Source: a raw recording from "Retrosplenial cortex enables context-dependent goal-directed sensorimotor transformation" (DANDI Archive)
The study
Thirsty head-fixed mice learn to lick for water within 1 s of a 3 ms deflection of one whisker, but only while one of two background noises plays (they alternate every 20 trials). Licking after a 10 ms tone is always rewarded. The authors study how context changes cortical activity between sensation and movement.

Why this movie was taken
It is one excerpt from a collection of sessions, not chosen for what it shows. Awake female mouse PB187 (C57BL/6; exact line inferred) expresses jRGECO1a; brighter means more neuronal population calcium, but blood volume and movement also alter brightness. One widefield panel shows left dorsal cortex through the cleared skull: anterior right, lateral up, midline at the bottom; the top right corner is outside the brain. Single cells are not resolved. Brown noise plays (whisker not rewarded). Whisker deflections: 2.9, 10.2 and 18.9 s, with first licks about 0.4 s later and no water; no-stimulus trial without a lick response: 26.9 s. Other movements are not listed. Each of 200 frames averages 15 raw frames (0.15 s), so fast sequences are blurred. Grey is dF/F minus each pixel's 25th percentile, -2.8% (black) to +8.1% (white), without haemodynamic correction. Pixels 27.8 µm.

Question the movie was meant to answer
Does cortical fluorescence change around whisker deflections and licks in the unrewarded context, and if so where and when?

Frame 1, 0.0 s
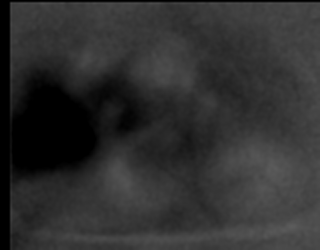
The dorsal cortex of this thirsty mouse turns a brief whisker touch into a decision to lick. In mice trained to lick after a whisker touch, the touch first excites primary and secondary whisker somatosensory cortex, then whisker motor, tongue-jaw motor, anterolateral motor and limb-trunk areas (PMC8285666). Calcium enters neurons as they fire, so jRGECO1a reports pooled spiking and synaptic activity, slowed by the indicator and mixed with blood-volume changes. The test is whether a deflection still spreads from sensory to motor cortex when brown noise signals no reward, although this mouse licks after all three deflections.

Now, 2.9 s before the first deflection, most of the cortex sits close to its own low baseline, with only faint elevations in lateral parietal, posteromedial and anteromedial frontal cortex. A large posterior territory, probably visual cortex, is the exception: it falls below the display floor, more than 2.8% under its 25th-percentile level. Whisker somatosensory cortex, just anterior to it, is also low, about 2% under. That could reflect a trough in spontaneous activity or more light-absorbing blood there; one frame cannot separate them. The cortex is therefore quiet but not uniform, and later responses will ride on this ongoing activity.

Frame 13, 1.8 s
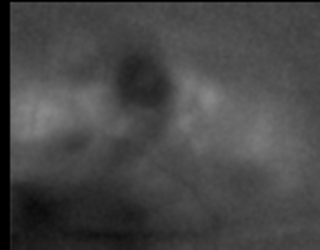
The cortex is generating its own activity more than a second before any deflection, so this sets the background against which evoked responses must be judged. Its areas do not rise and fall together. The putative visual territory recovers by 0.6 s, dips again until about 1.5 s, then swings above baseline within roughly 0.3 s. That reversal is faster than blood volume usually changes, so shifting neuronal calcium probably contributes. Farther anterior, a compact lateral focus at tongue-jaw somatosensory cortex brightens to nearly 4% near 0.6 s and 5% at 1.5 s, as might happen if the mouse moved its mouth or face; no movement record is available here.

Between these areas, a round patch about 0.4 mm anterolateral to the mapped whisker area, probably the anterolateral barrel field, dims by 1.2 s and stays low, while whisker cortex itself recovers by 1.5 s. Activity now extends weakly from the tongue-jaw focus into frontal cortex while posteromedial, probably retrosplenial, cortex dims. Vessels and the midline also change contrast, so blood or motion still contributes.

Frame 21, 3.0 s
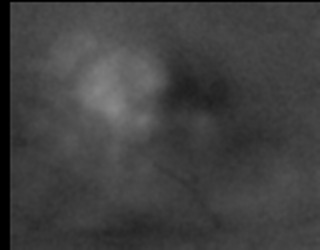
Whisker input has probably just reached the cortex. Within about 0.15 s of the 2.9 s deflection, two adjoining patches brighten by roughly 3% where the cortex had been dim: the stronger lies on primary whisker somatosensory cortex, the other, just lateral, on secondary whisker cortex. That is the focal pair a single-whisker deflection evokes in other mice (PMC8285666). The round area that dimmed before the deflection lies mostly anterolateral to the stronger peak. So fast a local rise suggests neuronal calcium, since blood-volume responses usually take longer, and it precedes the first lick by roughly 0.3 s.

The signal lands on a cortex that had just quietened. The visual and tongue-jaw somatosensory areas peaked near 2.0 to 2.2 s, then faded to a widespread low by 2.9 s. The tongue-jaw area now falls further, by up to 2%. Similar orofacial suppression follows touch in mice that must delay licking (PMC8285666), but here it could be the same ongoing fluctuation. No clear frontal rise has appeared. Because spontaneous swings were equally large, location and timing, more than amplitude, argue that this one is evoked.

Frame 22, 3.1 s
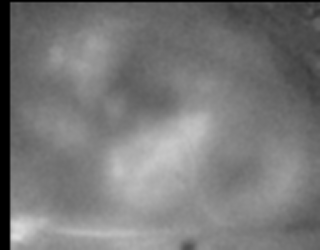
The cortex has shifted from a local whisker response to widespread activation at about the time of the first lick, near 3.3 s. Whisker areas hold their level, primary at 2.6% and secondary rising to 2.8%, but much of the cortex around them overtakes. A broad band medial and anteromedial to them rises by roughly 5 to 6% within one frame. That band probably covers limb and trunk somatosensory cortex and adjoining motor cortex, so the mouse is likely preparing or making a movement involving more than its tongue. Tongue-jaw somatosensory and motor cortex and anterolateral motor cortex climb from below baseline to about 2.5 to 3.3%, and with medial frontal cortex they form an arc around a dimmer core; these areas are expected to help plan and drive licking.

Whisker input could have recruited these areas, but body movement or arousal could do so too. The focal pattern favours calcium. The midline also jumps by about 5% and the off-brain corner changes texture, so brain motion probably contributes there; in a mouse with a calcium-insensitive marker, midline, vessels and edges brighten similarly without such cortical foci. At 0.15 s per frame, the order of motor activity and lick remains unresolved.

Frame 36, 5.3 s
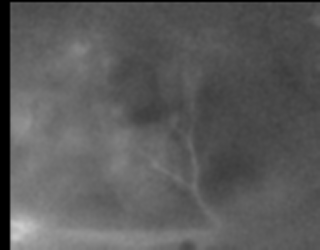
The cortical response outlasts the first lick and becomes far larger than the whisker response, so most of it probably reflects movement or arousal. By 3.5 s tongue-jaw somatosensory cortex has joined the limb-trunk band, at about 5%, while the frontal arc persists; tongue feedback could contribute. Limb-trunk cortex exceeds the 8.1% display ceiling by 3.6 s, and frontal cortex fades by 3.9 s. At 4.2 s, activity spreads posteriorly: the limb-trunk peak shifts posteromedially, primary whisker cortex surges to 6%, about twice its response to the deflection, secondary whisker cortex reaches 5%, and visual cortex follows at 6%. The off-brain corner changes most at this moment, so the mouse probably made a vigorous movement with self-generated whisking or whisker contact. With no water delivered, reward intake cannot explain this.

The response declines from 4.5 s. Limb-trunk cortex still holds about 3% at 5.0 s and 1 to 2% by 5.3 s. A branching vessel joining the midline, probably a vein, has turned from darker to brighter than the tissue. Delayed hyperaemia could do this, by absorbing tissue fluorescence and oxygenating venous blood, so this late dimming is not purely reduced firing.

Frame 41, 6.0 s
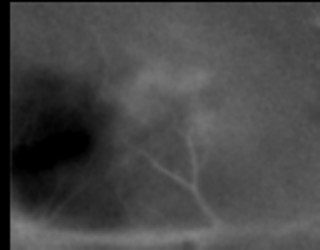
Posterior cortex is dropping into a deep trough about three seconds after the deflection, with no listed stimulus to drive it. An oblique band, probably within visual or medial higher visual cortex, dims from 5.6 s. A separate posteromedial patch, probably retrosplenial, follows at 5.8 s, and the two merge by 6.0 s, with the band's core below the display floor. Separate starting points and a fall over only a few frames suggest that neurons in connected areas fell quiet, perhaps as movement or arousal waned, letting calcium decline. Blood volume usually changes more slowly, though it may deepen the trough. The low resembles the opening one, so it need not be a consequence of the trial.

The branching vein's contrast was already near its peak before the trough opened and now holds there, so it tracks the preceding activation rather than this local low, as delayed hyperaemia would. Meanwhile, patches in the anterolateral barrel field and tongue-jaw somatosensory cortex brighten modestly from 5.8 s, perhaps through self-generated whisking, face movement or spontaneous activity.

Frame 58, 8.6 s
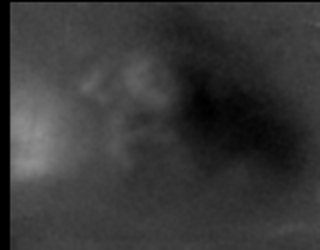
The cortex is cycling through local highs and lows of its own between trials, with no listed stimulus or lick. The visual trough does not simply widen: it largely lifts at 6.15 s, returns by 6.3 s, and at 6.45 s fills most of the putative visual territory and reaches into whisker cortex, then is gone by 6.9 s. Rebounds within a few frames suggest neurons resuming firing together, because blood volume would normally recover more slowly.

Other areas then take turns. Limb-trunk cortex rises to about 3% at 6.6 s and an auditory or temporal patch to about 3.5% at 6.75 s, although no tone is listed. Tongue-jaw somatosensory cortex brightens by 7.2 s, and the anterolateral barrel field joins it by 7.7 s while limb-trunk cortex dims, possibly through small whisker or face movements. By 8.6 s visual cortex is high, at about 3%, whereas an oblique band from tongue-jaw somatosensory into frontal motor cortex has dropped by more than 3% within about 0.6 s. Neurons there have probably fallen quiet, perhaps as the mouse became still.

The branching vein's contrast outlasts the visual trough and fades by about 7.4 s, as a slow vascular change would.

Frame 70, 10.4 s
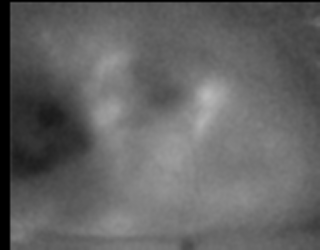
Sensory areas cycle strongly before the next deflection. At 8.9 s, 1.3 s early and with no listed stimulus, a compact patch in the anterolateral barrel field brightens while adjoining limb-trunk cortex falls below the display floor. Visual cortex is the strongest area from 8.7 to 9.2 s, peaking near 5% at 9.0 s, as the tongue-jaw and frontal areas also drop below the floor. The barrel patch lasts until 9.2 s, but by 9.4 s it has itself fallen below the floor. So steep a reversal suggests neurons falling quiet together, perhaps through inhibition. Retrosplenial (9.8 s) and visual (10.1 s) lows follow.

The 10.2 s deflection therefore meets a depressed anterolateral barrel field, although whisker cortex itself has recovered. By 10.4 s, before the first lick near 10.6 s, primary and secondary whisker cortex have each climbed to 3.5%, repeating the first trial's response. Tongue-jaw somatosensory cortex, limb-trunk cortex and whisker motor cortex are up at about 3%, so preparation to move, arousal or onward spread is already mixed with touch. Here tongue-jaw cortex rises rather than dips. Visual cortex stays low. Midline contrast changes too, so some brain motion is likely.

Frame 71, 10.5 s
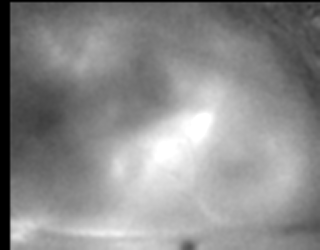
The whisker response again gives way to widespread limb-trunk and motor activation, at about the same delay as in the first trial. Primary and secondary whisker cortex stay near 3%, but are now overtaken. The strongest activity is in limb-trunk cortex, where two cores pass the 8.1% ceiling: one at its anterolateral end, the other farther posteromedial, perhaps forelimb and hindlimb areas. A smaller patch lies behind them. Tongue-jaw somatosensory and motor cortex exceed 5% and anterolateral motor cortex 4%, and frontal cortex again forms an arc around a dimmer core.

This repetition argues that the pattern belongs to the trial rather than to chance fluctuation. It does not show that touch alone drives it, because both trials end in a lick, due near 10.6 s, and probably body movement. Saturation comes sooner than after the first deflection, perhaps because movement began earlier or more vigorously. The midline brightens and the off-brain corner changes texture, so brain motion probably adds to a mainly calcium-driven rise.

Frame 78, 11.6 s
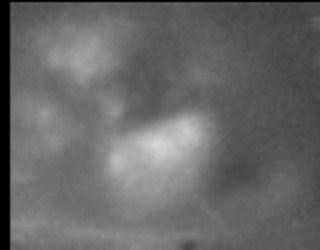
The cortex fires a second wave about 0.9 s after the deflection, which limb-trunk cortex then outlasts. By 10.8 s most areas have eased: limb-trunk cortex to just under 5%, tongue-jaw somatosensory and frontal cortex to about 3 to 4.5%, and primary whisker cortex to below 1%, so the touch response itself had ended. At 11.1 s they rebound together. Whisker cortex jumps back to 3.7%, as large as its response to the deflection, tongue-jaw cortex returns to 5% and anterolateral motor cortex to 3%. With no new deflection listed, self-generated whisking and continued licking or body movement are the likely causes, and whisker cortex also surged late in the first trial.

Tongue-jaw and frontal activity then fades to below 2% by 11.6 s, while limb-trunk cortex peaks near 6% at 11.3 to 11.4 s and is declining by 11.6 s. Posture or paw movement probably outlasts unrewarded licking, as after the first trial. The visual trough fills within two frames by 10.7 s, perhaps through arousal. Midline brightness drops abruptly at 11.4 s, suggesting less brain motion, but the limb-trunk peak survives this change and is therefore probably largely neuronal calcium.

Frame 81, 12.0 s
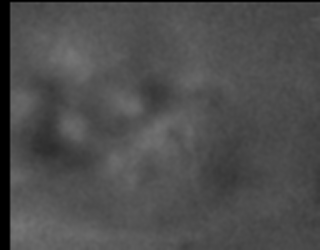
Limb-trunk cortex is shutting down about 1.8 s after the second deflection, probably as body movement ends and the input from limbs and motor areas stops. Its central core fades steadily from 11.6 s, while the posterior end holds until 11.7 s before following, so the population quiets unevenly. By 12.0 s only a faint streak is left. A fall to roughly a quarter of the peak within 0.45 s is quick for this indicator, which suggests firing dropped sharply and little new activity sustained the signal.

Quieting spreads beyond this area. A crescent in probable visual cortex falls below baseline, mostly between 11.8 and 12.0 s, around a small patch that stays higher, and a compact spot beside the barrel area dims too. After the first trial, posterior cortex dipped about 2.7 s after deflection; this earlier dip fits waning movement or arousal better than a fixed delay from touch. The midline dims as well, so blood volume or motion may contribute.

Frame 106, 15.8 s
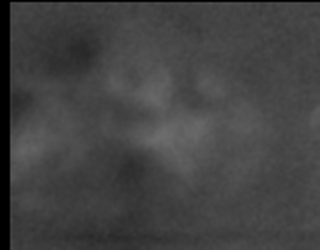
Visual cortex drops again about 3 s after a deflection, much as in the first trial. The shallow crescent is gone by 12.6 s, but from 13.1 s a trough fills posterior cortex, with a separate retrosplenial low. The trough flickers, lifting for a frame near 13.4 s before returning deeper, which suggests neurons alternating between firing and quiet rather than a slow blood change. By 13.8 s the retrosplenial low has recovered while dimming reaches whisker cortex, and by about 14.3 s the visual trough has filled. I was therefore too quick to reject a delay tied to the trial, although a similar trough opened the movie.

The branching vein brightens by 12.6 s, before this trough, and fades by 14.4 s. This favours a vascular change after activation, which may deepen the neuronal low.

Local activity then moves between areas: medial to the anterolateral barrel field at 13.2 s, tongue-jaw somatosensory cortex repeatedly from 13.7 to 15.2 s, and retrosplenial cortex at 14.6 s. At 15.3 s several foci in the barrel field and tongue-jaw cortex light together. No stimulus is listed, so small movements or spontaneous fluctuations probably drive these changes. By 15.8 s only modest activity remains.

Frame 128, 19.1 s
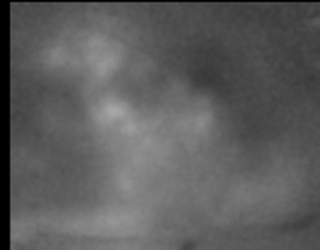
The whisker signal reaches primary and secondary whisker somatosensory cortex for a third time, now about 0.2 s after the 18.9 s deflection and before the first lick near 19.3 s. Both climb by 2.5 to 3%, to 3.6 and 3.2%, and a patch at neighbouring auditory or temporal cortex joins them, while the barrel field anterolateral to the touch site rises only modestly. Recurrence at the same two sites favours touch-evoked activity, and a single deflected whisker would be expected to drive a focal part of the barrel field. Limb-trunk, whisker motor and retrosplenial cortex are also up, at about 2 to 3%, so movement preparation or arousal may already be mixed in; sharp midline changes suggest some brain motion.

Beforehand, the cortex was cycling vigorously with no listed stimulus. The anterolateral barrel field burst to nearly 6% at 16.1 s, then a band from tongue-jaw to frontal cortex fell below the display floor at 16.4 s and recovered by 16.8 s. The barrel field burst again at 17.0 to 17.3 s, dropped by 18.0 to 18.2 s and recovered by 18.3 s. Self-generated whisking or spontaneous synchrony could drive such swings, which exceed the evoked response in size.

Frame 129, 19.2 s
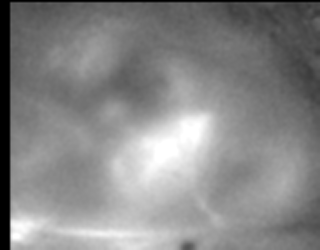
The cortex moves from the whisker-linked response to limb-trunk and motor activation for the third time, as the mouse is about to lick or just starting to (first lick near 19.3 s). Limb-trunk cortex climbs from roughly 2% to about 8% in one frame, with cores beyond the 8.1% ceiling, so steeply and focally that calcium, rather than blood volume, probably dominates. Its two saturated cores, probably forelimb and hindlimb areas, match the second trial.

Primary and secondary whisker cortex hold near 3% while their surroundings rise, so this surge is not simply a stronger whisker response. Tongue-jaw somatosensory cortex jumps to over 4%, and tongue-jaw and anterolateral motor cortex to over 3%, forming the frontal arc around a dimmer core again, as expected for preparing or making a lick.

Three repeats make the sequence reliable in this unrewarded context, but each includes a lick, so touch and movement remain confounded. Visual cortex also lifts, perhaps through arousal, while midline glare and new off-brain texture indicate that brain motion contributes.

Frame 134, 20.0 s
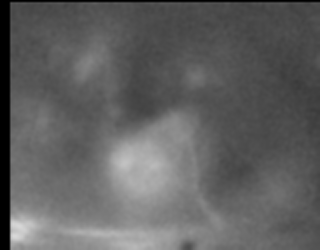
Movement-related activity crests and then retreats from front to back after the third lick. Limb-trunk cortex slackens slightly by 19.4 s while tongue-jaw somatosensory cortex brightens, as feedback from licking might cause. At 19.5 s limb-trunk cortex surges again, with its two cores merging above the ceiling, and primary whisker cortex climbs back to 3.8%, as if self-generated whisking accompanied the movement. This second wave comes about 0.6 s after deflection, against about 0.9 to 1.3 s for the whisker rebounds in the earlier trials, so it probably follows variable body movement more closely than touch.

By 19.6 s the tongue-jaw and frontal areas have faded sharply. The probable forelimb end follows, leaving a round posteromedial focus, perhaps hindlimb or trunk cortex, near 4 to 5% at 20.0 s; posture or hindlimb movement may outlast licking. The off-brain texture vanishes at 19.6 s, so reduced brain motion may sharpen the anterior drop, but the surviving focus favours genuine neuronal calcium. The anterolateral barrel field returns to baseline, while a posterolateral patch fades slowly. The branching vein again stands out as tissue dims.

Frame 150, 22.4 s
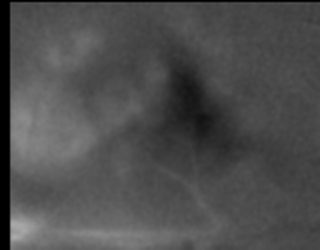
Limb-trunk cortex shuts down first, then the cortex returns to locally generated activity with no listed stimulus. The posteromedial focus loses more than half of its signal by 20.4 s, a fall quick enough to suggest that firing dropped sharply as body movement ended. The branching vein stands out from 20.4 to 21.9 s, most strongly near 21 s, and weakens by 22.4 s, again consistent with a slower vascular change after activation.

A compact patch in the anterolateral barrel field brightens by 21.5 s and fades by 22.2 s, perhaps through brief self-generated whisking, while whisker cortex at the touch site stays near baseline. Between 21.9 and 22.4 s, an oblique band from tongue-jaw somatosensory toward frontal motor cortex drops steeply. Similar lows at 8.6 and 16.4 s suggest that these connected areas tend to fall quiet together, probably during stillness, though no movement record tests this.

Visual cortex instead stays about 2.5% above baseline 3 s after deflection. This missing trough weakens my earlier trial-locked interpretation and favours ongoing fluctuation or behavioural state.

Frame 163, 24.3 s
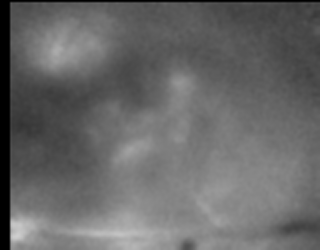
The cortex keeps generating its own activity between trials, moving from posterior sensory areas to frontal and whisker areas with no listed stimulus. Visual cortex rises at 22.6 s, partly fades, rises again at 23.4 s alongside probable retrosplenial cortex, then settles to about baseline by 24.3 s. The barrel field brightens broadly at 22.6 s. At 23.1 s its anterolateral part drops to nearly 3% below baseline together with frontal motor cortex, and one frame later bursts to almost 5%. So fast and local a reversal fits synchronous firing far better than a blood-volume change.

The tongue-jaw low persists to 23.4 s and has gone by 24.3 s. A small focus along its anterior edge stays active at 22.6 to 22.9 s, so these areas do not quiet as one unit, and stillness alone explains the low less well than I suggested.

At 24.0 s primary whisker cortex rises to over 3%, as much as after a deflection, with whisker motor cortex at 2.8% but secondary whisker cortex below 1%; self-generated whisking could explain that pairing. By 24.3 s frontal, tongue-jaw and limb-trunk cortex are all above 2%, and a posterolateral patch, perhaps auditory cortex, rises by 3 to 4% although no tone is listed. Changing midline contrast suggests that some motion contributes.

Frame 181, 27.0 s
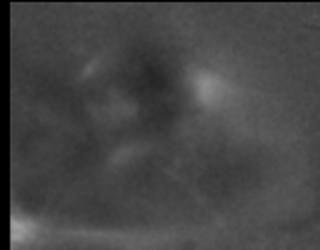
Limb-trunk cortex surges without any touch or listed lick, about 2.4 s before the no-stimulus trial. At 24.5 s it reaches about 5%, with a peak near 6%, while frontal and tongue-jaw cortex rise to 2.5 to 3%, whisker cortex to 2.7% and the auditory patch to about 3.5%. The pattern resembles a weaker version of the trials' motor phase and follows the whisker and whisker-motor activity at 24.0 s, so an unprompted body movement is the likely cause. It fades by 25.2 s. The surge therefore does not need a deflection.

Frontal, retrosplenial and visual cortex then build until 26.1 s, at about 2 to 4%, and visual cortex drops slightly below baseline by 26.6 s without a preceding touch or listed lick, which further favours ongoing fluctuation over a trial-locked trough.

Tongue-jaw somatosensory cortex strengthens from 25.6 s and stays active at 27.0 s, perhaps through small face movements that do not end in licking. Whisker cortex flickers to 2.4% at 26.7 s, just before the trial, and is fading at 27.0 s. About 0.1 s into the trial (26.9 s), whisker areas are falling and limb-trunk cortex is at baseline, unlike the deflection trials at similar delays, which supports a touch contribution there.

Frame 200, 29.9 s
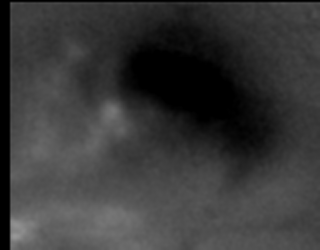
The no-stimulus trial passes without a whisker response or a limb-trunk surge. Primary whisker cortex slips slightly below baseline and secondary whisker cortex stays under 1%, and limb-trunk cortex is under 1% at 27.4 s and below baseline at 27.9 s, when deflection trials showed strong activity. Trial timing is thus not the cause; the unprompted surge at 24.5 s points to movement, though one trial cannot separate touch from movement. An auditory or temporal patch does flare to about 6% at 27.4 s and is nearly gone by 27.9 s. It lies posterolateral to the whisker areas, so it does not imitate the touch response.

Spontaneous cycling then dominates. Visual cortex stays raised from 27.9 to 29.6 s. Tongue-jaw somatosensory cortex peaks at 28.5 s and falls below the display floor by 28.9 s; the anterolateral barrel field bursts to more than 5% at 29.3 to 29.4 s, and by 29.9 s a deep low joins both areas and reaches toward frontal cortex. Barrel highs before 9.4 and 18.0 s also ended in lows, suggesting synchronous firing followed by shared silence, probably through inhibition or withdrawn excitation. Such local reversals are too fast for blood volume alone.

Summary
Whisker touch reaches cortex through brainstem and thalamus, and sensory areas can then recruit the motor areas that drive licking. Here, jRGECO1a reported a cortex that was never quiet. Local highs and lows moved between visual, barrel, tongue-jaw and retrosplenial areas, including a visual trough at 0.0 s, before any stimulus. After each deflection (2.9, 10.2 and 18.9 s), primary and secondary whisker somatosensory cortex rose by about 3% within roughly 0.2 s. One frame later limb-trunk cortex rose steeply, with tongue-jaw cortex, anterolateral motor cortex and a frontal arc (3.1, 10.5 and 19.2 s), shortly before or around the first lick. Whisker cortex then rose again without a new deflection (4.2, 11.1 and 19.5 s), and limb-trunk activity outlasted the frontal rise, probably because body movement continued. As it collapsed, a branching vein stood out for a second or two, suggesting a slower vascular change. A weaker limb-trunk surge came unprompted at 24.5 s, but the no-stimulus trial (26.9 s) had neither a whisker response nor a surge. The movie ended in spontaneous cycling, with a deep low across the barrel and tongue-jaw areas (29.9 s).

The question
Partly answered. Fluorescence does change in the unrewarded context. Primary and secondary whisker cortex rise together at 3.0, 10.4 and 19.1 s, alone at first in the first trial but already mixed with wider activity in the other two. Limb-trunk, tongue-jaw and anterolateral motor cortex follow strongly at 3.1, 10.5 and 19.2 s. The no-stimulus trial lacks both steps. Every deflection was followed by a lick within about 0.4 s, so touch, lick preparation, body movement and arousal cannot be separated here. Two comparisons help. The limb-trunk surge at 24.5 s needed no touch or listed lick. In another session of this mouse, with the rewarded noise, the surge came about 0.5 to 1 s before slower licks, so it is not simply a consequence of licking. In a mouse with a calcium-insensitive marker, midline, vessels and edges brightened around licks without focal cortical areas, so the focal pattern is probably calcium while the midline signal need not be. Slow frames, brain motion and uncorrected blood signals still blur the order. With no rewarded block in this movie, context effects are untested.

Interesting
1. Limb-trunk cortex gave the largest signal in every deflection trial, outlasted frontal activity and also surged unprompted (24.5 s). Whole-body movement, rather than licking or touch itself, may dominate this signal. I am moderately confident; video of paws and trunk, regressed against fluorescence, would test it.

2. An oblique territory from tongue-jaw toward frontal cortex repeatedly fell together (8.6, 16.4, 22.4 and 29.9 s), usually while visual cortex was raised, and some barrel bursts ended in lows (9.4, 18.0 and 29.9 s), though others did not. Connected areas may fire synchronously and then fall silent, as in quiet-wakefulness slow oscillations. The lows are clear but their cause is uncertain. Silicon-probe recordings with pupil and whisker tracking would show whether spiking stops and in which state.

3. Primary whisker cortex rose again at 4.2, 11.1 and 19.5 s, to 6.0, 3.7 and 3.8%, matching or exceeding its response to the deflection, and reached 3.4% with whisker motor cortex at 24.0 s. Self-generated whisking or whisker contact during movement could drive this and could mask any effect of context on later activity. Confidence in the rises is high and in their cause is low; whisker video, or trimming all whiskers but the stimulated one, would test it.

